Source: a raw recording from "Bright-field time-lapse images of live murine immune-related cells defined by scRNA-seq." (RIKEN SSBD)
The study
The depositors filmed single live mouse cells in bright field, then isolated each with an automated cell picker and profiled it by single-cell RNA sequencing, which gave its type. One set covers three cell lines (T cell, leukemia, hematopoietic progenitor); the other covers primary blood CD4+ T, CD8+ T and B cells.

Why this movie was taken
It is one recording of many in a collection that pairs label-free movies with sequencing-defined cell types; it was not chosen for any event. It shows one cell typed as the T cell line, from the three-line set, imaged as a mixture (inferred from the file name). No treatment or control is recorded; medium, temperature and substrate are unknown. Greyscale transmitted light, 20x objective, one focal plane: brightness is optical contrast and depends on focus, not a reporter. 30 frames, 1 min apart, 0 to 29 min. The field is 32 x 32 µm, enlarged 4x to 0.08 µm per pixel, so fine detail is interpolated; contrast is fixed. The crop appears re-centred on the cell in each frame (inferred), so travel cannot be read. Any other cell in view is of unknown type.

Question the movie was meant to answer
What do the shape, outline and internal texture of a live cell of this type look like over about half an hour, and do they change?

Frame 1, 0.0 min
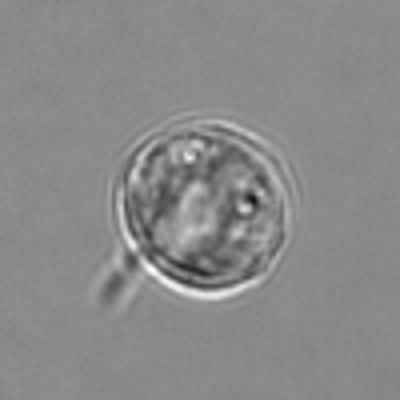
This is a single living mouse cell, later typed by its RNA as the T cell line. In T cells generally, a large nucleus fills most of the volume and a thin rim of cytoplasm holds mitochondria, lysosomes and lipid droplets. Beneath the membrane, a contractile actin cortex sets the shape: even tension keeps a suspended cell round, while local actin assembly or cortical weakening produces ruffles, blebs or a polarised front and rear uropod. Without a label, contrast comes from refractive index and focus, so the recording tests whether outline and internal texture alone reveal such activity over half an hour.

At the start the cell is rounded and unpolarised, about 13 µm across, which suits a large, cycling line cell better than a small resting lymphocyte. Its continuous edge suggests an intact membrane under fairly uniform tension. Faint parallel lines already follow the margin opposite the stalk; cells in companion recordings carry similar lines outside a pale rim, so they may be optical fringes, and a layered edge alone is weak evidence of lifted membrane. Two compact refractile bodies near the periphery are probably lipid droplets or vesicles, and the smoother central area may be nucleus, though its boundary is not resolved. The one break in symmetry is a narrow stalk, 4–5 µm long, at the cell margin. It could be a uropod-like extension or a tether to the substrate, or attached material; whether it moves or retracts should help decide.

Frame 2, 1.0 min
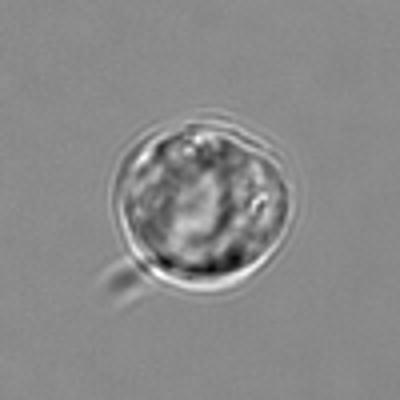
The cell's cortex is active rather than static: within a minute the near-circular outline has become slightly broader and acquired a shallow flattening on the shoulder opposite the stalk. Locally uneven actomyosin tension or a low, broad bulge beside the flattened stretch could produce this. A small roll of a not quite spherical cell would look similar. No distinct bleb or leading front has formed, and the edge remains continuous.

The stalk stays joined near the same part of the margin but swings by roughly 20–25° and appears a little shorter. The refractile bodies do not turn with it, so it pivots about its base rather than being carried by in-plane rotation of the cell. That weakens the idea of a rigid, fixed tether; a flexible protrusion or loosely attached material both still fit.

Inside, the compact body opposite the stalk has lost its sharp contrast and the peripheral texture has rearranged. Organelle movement probably contributes, but a focus shift or tilt could also explain it.

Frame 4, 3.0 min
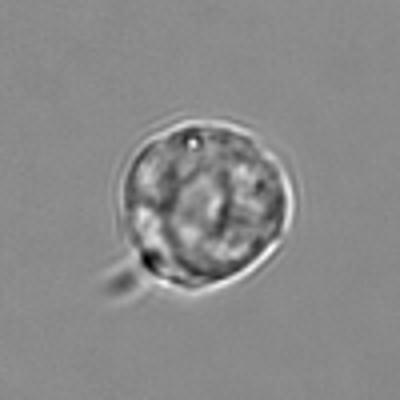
The cell keeps reshaping its cortex without committing to a direction. The shallow flattening opposite the stalk shrinks to a slight notch by 3 min, while new straight stretches and a blunt corner form along the margin beside the stalk, at almost unchanged diameter. Shifting, local actomyosin tension or low bulges would do this, with cytoplasm redistributing rather than volume changing. Tilt of an uneven cell remains possible.

The stalk tips by some 10–20° at 2 min and returns by 3 min, keeping its attachment site. This back-and-forth motion suggests passive wobbling about a stable base more than growth or retraction, and does not decide between protrusion and attached material.

Inside, the smooth central oval and its dark border persist, so they are probably a real structure such as nucleus or a nuclear fold. At 3 min a curved boundary separates a clearer peripheral pocket near the stalk, perhaps cytoplasm beside the nucleus. The refractile granule persists near the margin, but its sharper look and the thinner cell rim suggest some focus change.

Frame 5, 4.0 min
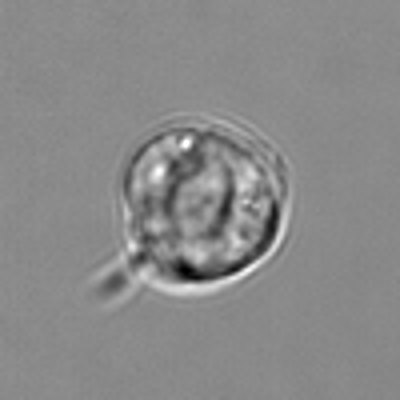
The cell's outline is still being reshaped, but its most striking change need not be a new protrusion. On the side opposite the stalk a pale crescent, about 1–2 µm wide and clear of granules, separates the dark edge of the cell body from faint outer lines. Similar lines lay there at 0 and 2 min and gave way to a single notched edge only at 3 min, so a layer has returned rather than appeared for the first time. A thin actin ruffle or a low bleb could produce it. So could optical fringes: companion cells have similar fine lines outside a pale rim, and in one round, quiet cell this rim is also widest in the same direction.

The blunt corner beside the stalk has rounded off, and the margin now tapers toward the stalk's base. The stalk keeps its direction and attachment. A front opposite a tapering stalk would fit early front–rear polarity, with the stalk as a uropod-like rear, but with the front itself uncertain, one frame cannot establish this.

The clear pocket near the stalk is gone, so it was not a stable compartment. The central oval persists between its dark borders; brighter granules may partly reflect focus.

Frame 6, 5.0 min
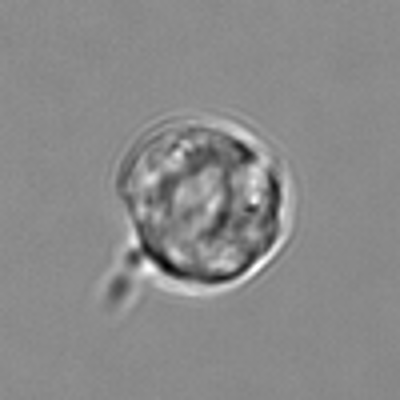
The cell now bulges about a quarter-turn around its periphery from the layer seen at 4 min. There a new low crescent, about 1 µm deep, ends in an abrupt shoulder. Its smooth outer contour, with a second line inside it, favours a bleb over an actin sheet: membrane lifts off the cortex, then a rebuilt actomyosin cortex pulls it back. In other cells a bleb expands for about 10–30 s and retracts over 1–2 min (PMC4632591), so images a minute apart catch only parts of such a cycle. Opposite the stalk a pale rim still lies outside the body, but its fine lines have faded and the dark margin beneath it is now broken by an indentation. Whether the new crescent is a second bleb or one travelling around the edge cannot be told at this interval, and tilt or fringes remain possible.

The early front–rear polarity considered at 4 min is weakened. The body no longer tapers into the stalk, which swings again by about 20–25° and looks beaded, joined at most by a narrow neck. That suits a thin tether or attached material better than a uropod.

The central oval persists, while the granules around it have rearranged or changed focus.

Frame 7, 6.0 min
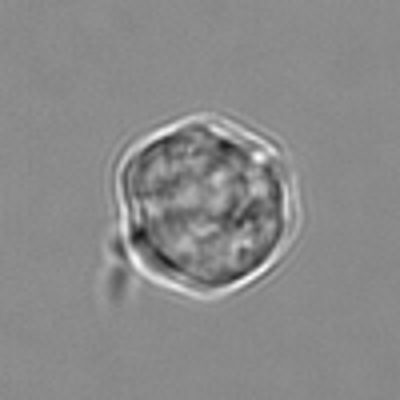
The cell's surface now stands outward in several places at once, which suits blebbing better than a single advancing front. Its outline has become a rounded polygon, and its visible footprint grows by roughly a tenth within the minute. The abrupt shoulder is gone and the indented margin below it has filled out, with a clear pocket about 1 µm deep beside the stalk between the new outer edge and a dark inner line. That line could be old cortex left behind as membrane detached, and the corners places where neighbouring bulges meet. The layer opposite the stalk is still there, again finely lined. It may be lifted membrane, but its persistence there also suits an optical fringe. The deepest bulge lies farther around the cell than the crescent of 5 min, so a bleb travelling around the periphery is possible, but so are separate blebs.

The stalk swings again and looks fainter, apparently displaced by the bulging margin; it shows no sign of acting as a rear.

The central oval has lost its dark borders, so my nuclear reading is weaker. The brighter, thinner rim suggests a focus change or roll, which may explain this and part of the larger footprint.

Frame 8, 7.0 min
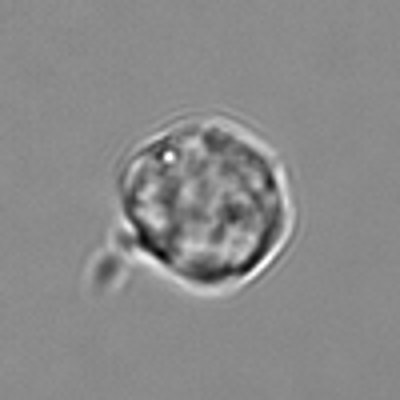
The cell has taken back the bulge beside the stalk, as expected when a bleb retracts. The outer edge there has drawn in about 1 µm to meet the dark inner line, closing the clear pocket and leaving a flattened to slightly concave margin. Probably actomyosin reassembled under the lifted membrane and pulled it in. The thicker dark band along this stretch could be that compacted cortex, or simply a steeper or refocused edge. A narrow crescent on the adjoining shoulder and a pale layer opposite the stalk show that the rim remains uneven elsewhere, in surface or in focus.

The stalk swings outward by about 20–30° as the bulge goes, and its beaded tip is clear again, apparently joined through a small node at the indentation. So the bulge had probably pushed it aside without shedding it.

A bright granule now lies about 7 µm from the one seen at 6 min. Transport, cell roll, or a second granule coming into focus could explain this. The reshuffled texture makes a roll plausible, and the central oval can no longer be followed.

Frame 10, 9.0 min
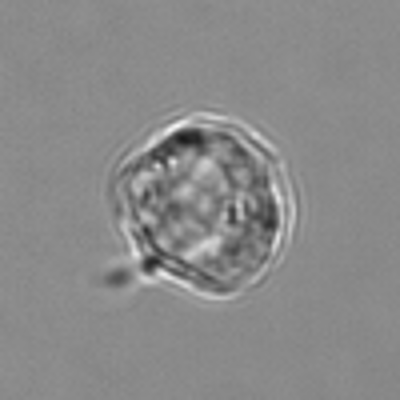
The cell keeps remodelling its surface around a comparatively stable interior, which favours real cortical activity over rolling as the main cause. The bright granule near the margin resolves into a neighbouring pair and stays nearly in place, as does a dark spot across the cell, while the outline changes each minute.

At 8 min the side opposite the stalk puts out a thin, pointed flap about 1–2 µm long, with a notch beneath it. This suits a folded actin ruffle better than a round bleb, so my leaning toward blebbing alone was too narrow. By 9 min the flap is gone and a low, thin layer follows that side. Beside the stalk, paired lines about 1 µm apart reappear where the last bulge was withdrawn, perhaps a new lift of membrane from the cortex, although focus fringes could exaggerate these layers.

The stalk swings about 20° each minute in the same direction, mainly because its dark basal node shifts 2–3 µm with the margin. It stays coupled to the moving surface, but whether it belongs to the cell is still unclear.

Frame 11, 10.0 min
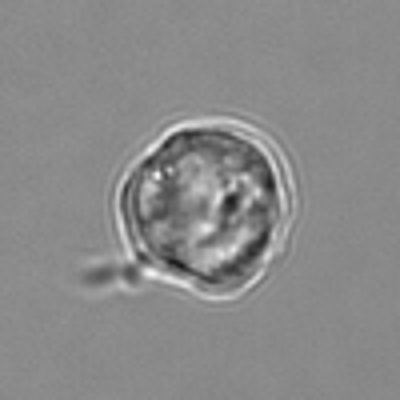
The cell draws in its corners along much of the outline while lifting its surface at two sites flanking the stalk. On one side, smooth outer and inner contours run parallel about 1 µm apart. On the other, a rounded bulge 1–1.5 µm deep, clear of granules, sits outside a dark inner band. Both suit low blebs, with membrane lifted off a cortex that stays behind as the inner line, although focus fringes may exaggerate the layering. Between them the paired lines have merged into one, as if that lift was withdrawn. The thin layer opposite the stalk persists.

The granule pair and dark spot remain recognisable, but the line joining them turns by 10–15°, so a small roll or internal shift adds to the cortical activity. The stalk's node does not follow this turn: it moves outward 1–2 µm to just beyond the margin. It is therefore only loosely coupled to the cell interior, and a flexible tether or attached material remains likelier than a uropod.

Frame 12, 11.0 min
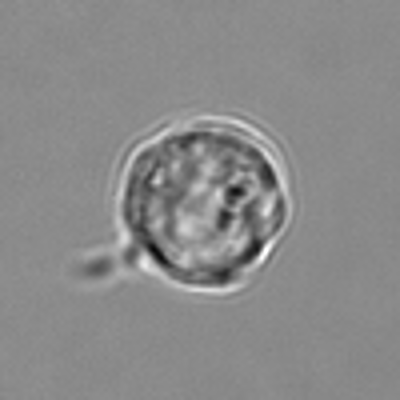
The cell withdraws one bulge while its surface swells elsewhere, so the rounding of the outline is again local. The granule-free bulge beside the stalk has mostly collapsed: its outer edge now lies close to the dark inner band. This fits a bleb pulled in by rebuilt actomyosin. Roughly a quarter-turn away, opposite the stalk, a blunt lobe about 1–1.5 µm deep protrudes between two thick dark segments of margin. Unlike the earlier clear layers, it contains a bright, textured patch, so cytoplasm has probably pushed through a locally weakened stretch of cortex. A roll bringing an uneven side into profile could look similar. The paired contours on the stalk's other flank have blurred, leaving withdrawal or defocus unresolved.

Inside, one granule of the pair is no longer distinct, and a second dark spot has appeared beside the first; organelle movement or a focus change could do this. The stalk's node shifts about 1.5 µm along the margin and its tip swings about 20°, still without acting as a rear.

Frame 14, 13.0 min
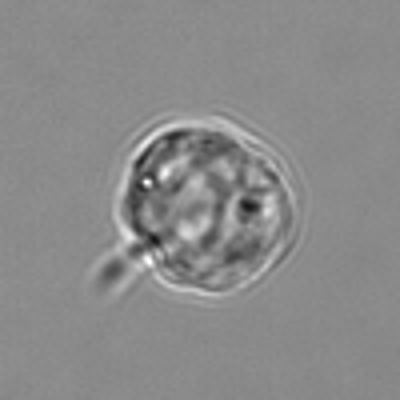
The cell has widened its bulging side opposite the stalk instead of simply pulling the blunt lobe back in. At 12 min the lobe merges into a corner beside a straight facet. By 13 min that facet has filled out into a smooth curve, and a dark patch like the earlier marginal band lies about 2 µm inside the edge. Cytoplasm has probably spread beneath membrane lifted past older cortex, as in a broad bleb; roll or refocusing could mimic this. A clear layer beside the stalk widens at 12 min, then fills with texture.

The granule pair becomes distinct again, so its apparent loss at 11 min was probably defocus. A pale central oval with a dark border also reappears, modestly reviving the nuclear reading.

The stalk swings about 30–40°, mostly in the first minute. Its node now meets a dark spot just inside a pinched margin, suggesting firmer attachment than I inferred at 10 min, although overlap could produce this and its origin remains open.

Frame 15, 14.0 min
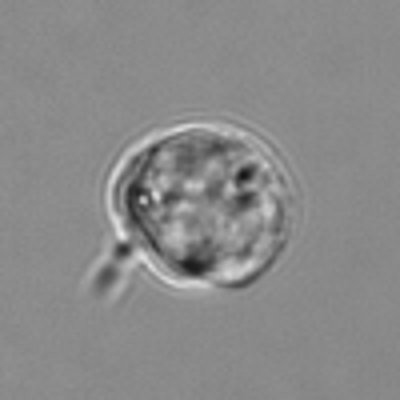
The cell has lifted a broad stretch of membrane around the stalk, and its contents appear to turn inside. A clear, granule-free layer about 1.5–2 µm deep now extends to both sides of the stalk's base, between a smooth outer edge and a continuous dark inner line. This suits a wide bleb, with fluid filling the space beneath detached membrane and older cortex left as the inner line, though fringes may exaggerate it.

The granule pair and dark spots shift in opposite directions on opposite sides, a turn of roughly 15–30° depending on which of the two dark spots is the one seen at 13 min, while the stalk's base keeps its place around the periphery. The interior is therefore more mobile than I described at 9 min; cytoplasmic flow or a partial roll could both do this.

The node moves about 1 µm outward with the membrane, leaving the dark spot it seemed to join at 13 min. That join was probably overlap: the stalk sits on the surface, not in deeper cortex. The central oval is lost again, so the nuclear reading remains weak.

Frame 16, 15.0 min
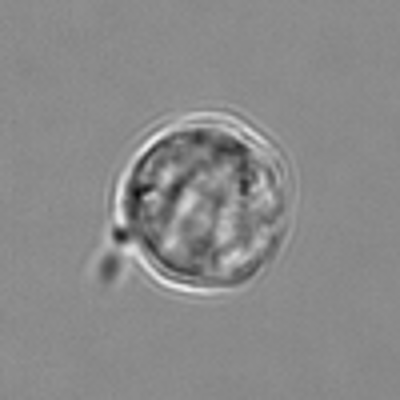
The cell takes back part of its broad bleb. On one flank of the stalk the clear layer has closed within a minute, bringing the outer edge against the dark inner band, as when rebuilt actomyosin pulls a bleb in. On the other flank the layer persists and reaches farther around the periphery. The second contour about 1 µm outside the body opposite the stalk sharpens, but a layer has lain there for most of the recording so far, so it need not be newly lifted membrane; fringes may produce much of it. The cell's long axis changes direction with little change in overall size, so shape is probably being redistributed rather than volume gained.

Inside, the granule pair, dark spots and dark marginal patch give way to oblique bands and an angular dark line. These could be nuclear folds or rearranged cytoplasm, but roll or refocusing is at least as likely, so I can't tell whether the turn inferred at 14 min continued.

The stalk's node shifts a little over 1 µm, mainly along the margin and hardly inward, so it slides with or over the surface rather than simply being drawn in with the retracting edge.

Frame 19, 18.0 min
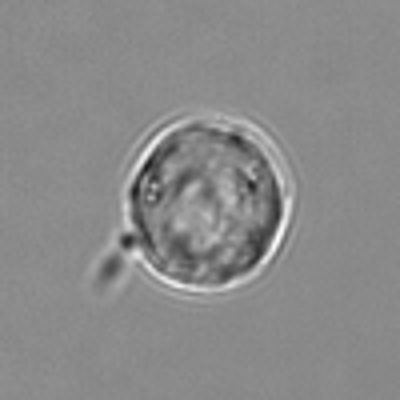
The cell passes through another round of surface lifting and retraction and ends smoother. At 16 min a layered lift beside the stalk draws the margin out into a corner near its base; by 17 min this closes onto a thick dark band, probably compacted cortex, though a refocused edge could look similar. Meanwhile the outline becomes polygonal and a clear pocket, about 1 µm deep, opens a quarter-turn or so from the stalk. By 18 min that too has gone, leaving a gently oval edge with one thin layer opposite the stalk. Most blebs seem to have been pulled in together, a temporary lull rather than proven quiescence.

The granule pair returns by 16 min and stays within about 1 µm, as do dark spots across the cell, although the pair itself pivots. The turn at 14 min therefore did not continue, and the loss of the pair at 15 min was probably defocus. A central pale oval with a partial dark border is again visible, compatible with nucleus.

At 16 min the stalk's node stands clear of the margin, about 1 µm farther out than a minute before, with an unbroken pale rim between; by 18 min it again lies against the edge. An unseen thread or a sticky contact could hold it, but continuity with the membrane is not shown.

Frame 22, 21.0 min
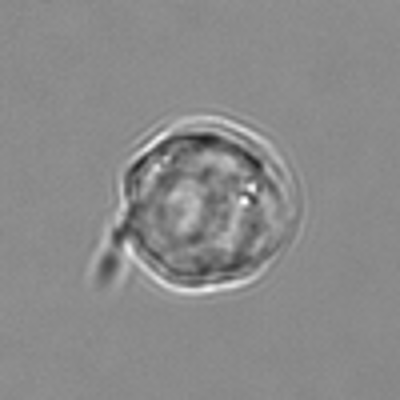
The cell ends its lull within a minute, so the smooth outline at 18 min was brief. At 19 min the side opposite the stalk becomes notched between low bulges, probably where membrane lifts between points still held by the cortex. By 21 min these have given way to a broader swelling with no dark marginal band, probably cytoplasm pushed past weakened cortex, though a tilted edge could look similar. Thin layers flank it. Near the stalk the margin is angular and indented, tapering to the base. Local contraction there could help drive the swelling, but one frame does not establish polarity.

Two granule pairs, 7–8 µm apart, are now in focus. This makes a second granule likelier than rapid transport at 7 min. The pairs move about 2–2.5 µm in opposite directions, a turn of roughly 30° in the opposite sense to the one at 14 min, while the stalk's base shifts less than 1 µm. The interior thus rocks back and forth rather than rotating steadily, through flow or partial roll, and independently of the stalk. The pale central oval remains compatible with nucleus.

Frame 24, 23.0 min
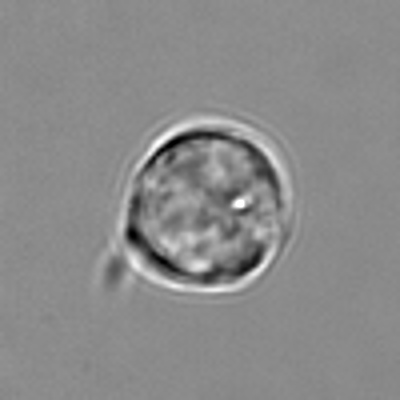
The cell withdraws the broad swelling opposite the stalk and rounds up again, so the 21 min shape was another transient bulge, not the start of a lasting front. By 22 min the swelling has drawn in and the indented margin near the stalk has begun to fill out. By 23 min the outline is almost circular and about 1–1.5 µm shorter along its former long axis. A rebuilt actomyosin cortex probably pulled the bulge back, displacing cytoplasm toward the indentation. A thick dark rim now encircles most of the cell. Compacted cortex could contribute, but coarser internal texture suggests a focus change. The rim is broken opposite the stalk, where a thin pale layer may be remaining lifted membrane.

The bright granule pair stays within about 1 µm while merging into one spot, so the interior turn did not continue. The other pair and the pale oval fade, probably through defocus.

The stalk's node now coincides with a dark corner of the margin, its neck no longer distinct; the stalk remains close by, but attachment cannot be confirmed.

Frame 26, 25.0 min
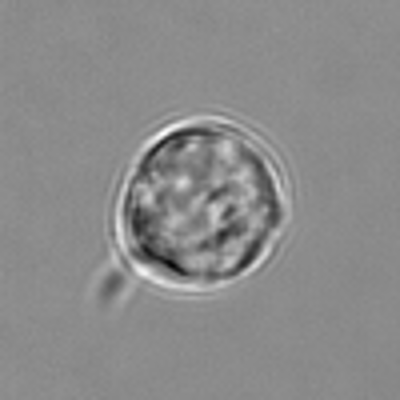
The cell's rounding at 23 min lasts no longer than its earlier lull: within a minute the surface lifts again. At 24 min a clear, layered crescent, roughly 1 µm deep and ending in an abrupt shoulder, forms opposite the stalk. By 25 min it has thinned, leaving a small corner beside a slight concavity, while the margin near the stalk swells outward by about 1 µm over a dark inner line. One low bleb is probably being pulled in as membrane lifts at the opposite side, though focus fringes may exaggerate both layers.

The bright granule shifts about 2 µm inward at 24 min, then loses its contrast among oblique dark bands. Cytoplasmic flow or a small roll could move it; defocus probably contributes to the fading.

The stalk moves out with the swelling margin, while the dark corner remains only as a diffuse patch inside the cell. That corner was therefore probably cortex or cytoplasm, not the stalk's node as I read it at 23 min.

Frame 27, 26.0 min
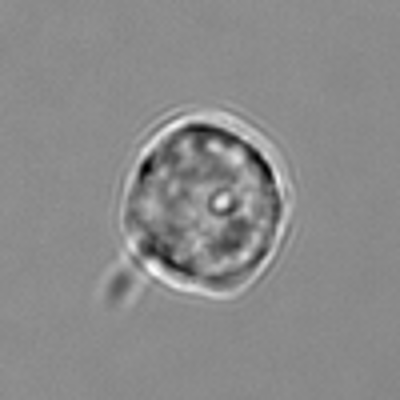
The cell shifts its surface lifting around the periphery again. Near the stalk, the swelling of 25 min flattens toward its dark inner line. A low lobe about 1 µm high appears farther along the same margin, past a slight concavity. Its grey interior, outside a faint older edge, suggests that fluid or cytoplasm entered beneath newly detached membrane, perhaps pushed sideways from the flattening stretch. Separate blebs would look the same. Opposite the stalk, the small corner smooths out and a pale layer widens beside a thicker dark band, so the withdrawal I inferred there was incomplete or has already reversed, although fringes may exaggerate the layer.

Inside, a bright body with a dark ring becomes distinct only about 1.5 µm from where the bright granule was last clear at 24 min. It is probably the same lipid droplet or vesicle returning to focus after fading at 25 min, so nothing suggests that it is newly formed.

The stalk shifts slightly with the margin.

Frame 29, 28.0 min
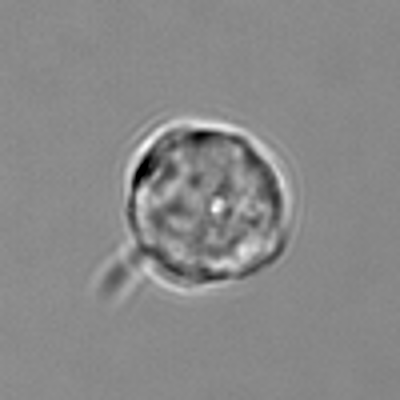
The cell pulls in two lifted stretches of membrane and shifts its bulging again, still with no lasting front. At 27 min the pale layer opposite the stalk becomes a double-contoured crescent about 1 µm deep that ends in a shoulder, suiting a bleb with old cortex as its inner line. By 28 min it has thinned against the dark margin. The lobe of 26 min blunts, then flattens inward by about 1 µm, probably under rebuilt actomyosin. Farther around the same side, a blunt corner with bright, textured contents appears, perhaps cytoplasm displaced sideways. A thin layer remains beside the stalk, though fringes may exaggerate it.

The bright body breaks into speckle at 27 min and returns within about 1 µm, so defocus probably explains its loss. A dark marginal patch also keeps its place, arguing against a large roll.

The stalk's narrow neck again appears to meet a pinched margin, making attachment likelier than at 23 min, although overlap remains possible.

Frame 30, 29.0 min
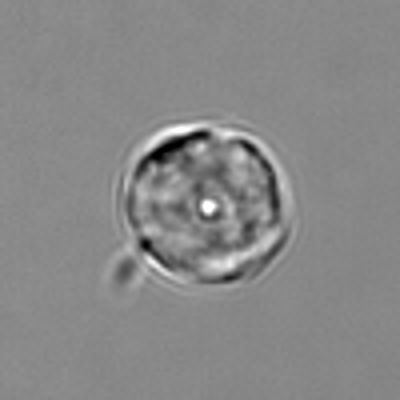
The cell ends the recording still remodelling its surface, without having settled on a front. The blunt corner of 28 min spreads into a low crescent, roughly 1–1.5 µm deep, with a bright band inside its outer edge. Fluid or cytoplasm has probably spread beneath lifted membrane. The layer beside the stalk closes against its dark inner line, as in a retracting bleb, and a small notch opens between dark marginal bands on the far side, perhaps uneven cortical contraction. Refocusing may exaggerate all three.

The bright body stays within about 1 µm; its stronger contrast and concentric ring suggest better focus, not growth. The stalk looks shorter and fainter, probably tilted, and its neck is unclear, so its origin and attachment remain unresolved.

Over 29 minutes the cell kept its rounded form and roughly 13 µm diameter, while its outline changed minute by minute. Repeated low blebbing is the best explanation, but actin, membrane and nucleus were not directly identified, and much of the internal change cannot be separated from focus or roll.

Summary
In T cells generally, a contractile actomyosin cortex holds the membrane round. Where membrane detaches or cortex weakens, internal pressure pushes out a bleb within 10–30 s, and rebuilt cortex pulls it back over 1–2 min (PMC4632591), so images a minute apart catch only parts of a cycle. This cell probably ran that cycle repeatedly. It began rounded, about 13 µm across. A low crescent at 5 min and a pocket beside the stalk at 6 min, which closed at 7 min, are its first convincing lifts. A pointed flap at 8 min looked more like a ruffle. A lobe at 11 min broadened by 13 min, and a wide lift formed around the stalk at 14 min and partly closed at 15 min. The outline smoothed at 18 min, swelled opposite the stalk at 21 min, rounded at 23 min, then bulged again through 29 min. A pale, lined layer opposite the stalk is present for most of the recording and is at least partly optical. No lasting front formed, and overall size changed little apart from a brief, perhaps focus-related, enlargement at 6 min. The interior rocked one way by 14 min and back by 21 min. The stalk swung throughout without acting as a rear.

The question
The movie answers partly. This live cell is rounded and unpolarised, with a continuous edge that moves locally by about 0.5–1 µm in a typical minute and 1–2 µm in the largest changes: near-circular at 0 and 23 min, polygonal at 6 min, broadly bulged at 13 and 21 min, notched at 29 min. That outline change is clear; blebbing is its likeliest cause. The texture is coarse and granular, with refractile bodies and sometimes a pale central oval (13, 21 min) compatible with nucleus. Texture changes too, but one focal plane cannot separate organelle movement from roll or defocus. These features are no signature of the line: of three companion cells typed the same way, one is round with passing notches, one elongated and pinched, and one crowded with large vacuole-like inclusions, while a progenitor-line cell stays almost circular for most of its recording.

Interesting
1. Bulges repeatedly changed site, sometimes to neighbouring margin (5–6, 25–28 min). This could be a bleb travelling around the cortex, or separate blebs in a cell unable to polarise or under stress; T cells whose microtubules are depolymerised often move by blebbing (PMC2808253). I am fairly confident that sites shift, but not that blebs travel. Imaging membrane and F-actin every few seconds, with and without myosin II inhibition, plus a viability dye, would test this and exclude fringes.

2. The stalk swings yet keeps its place near the margin, even when granules turn by roughly 15–30° one way (14 min) and about 30° back (18–21 min). At 16 min its node stands just clear of the cell. It could be a membrane tether, a flexible protrusion or attached debris. Its loose coupling to the interior is moderately supported; its origin is unknown. Membrane dye with confocal stacks would show continuity.

3. A bright refractile body, first seen near the side opposite the stalk at 20–23 min, is probably the ringed body of 26–29 min. If so, it moved about 3 µm toward the middle of the cell, mostly in a 2 µm step at 24 min. It may be a lipid droplet or vesicle carried inward, or displaced by roll; confidence that it is one body is moderate. Neutral-lipid and lysosomal dyes with z-stacks would identify and follow it.

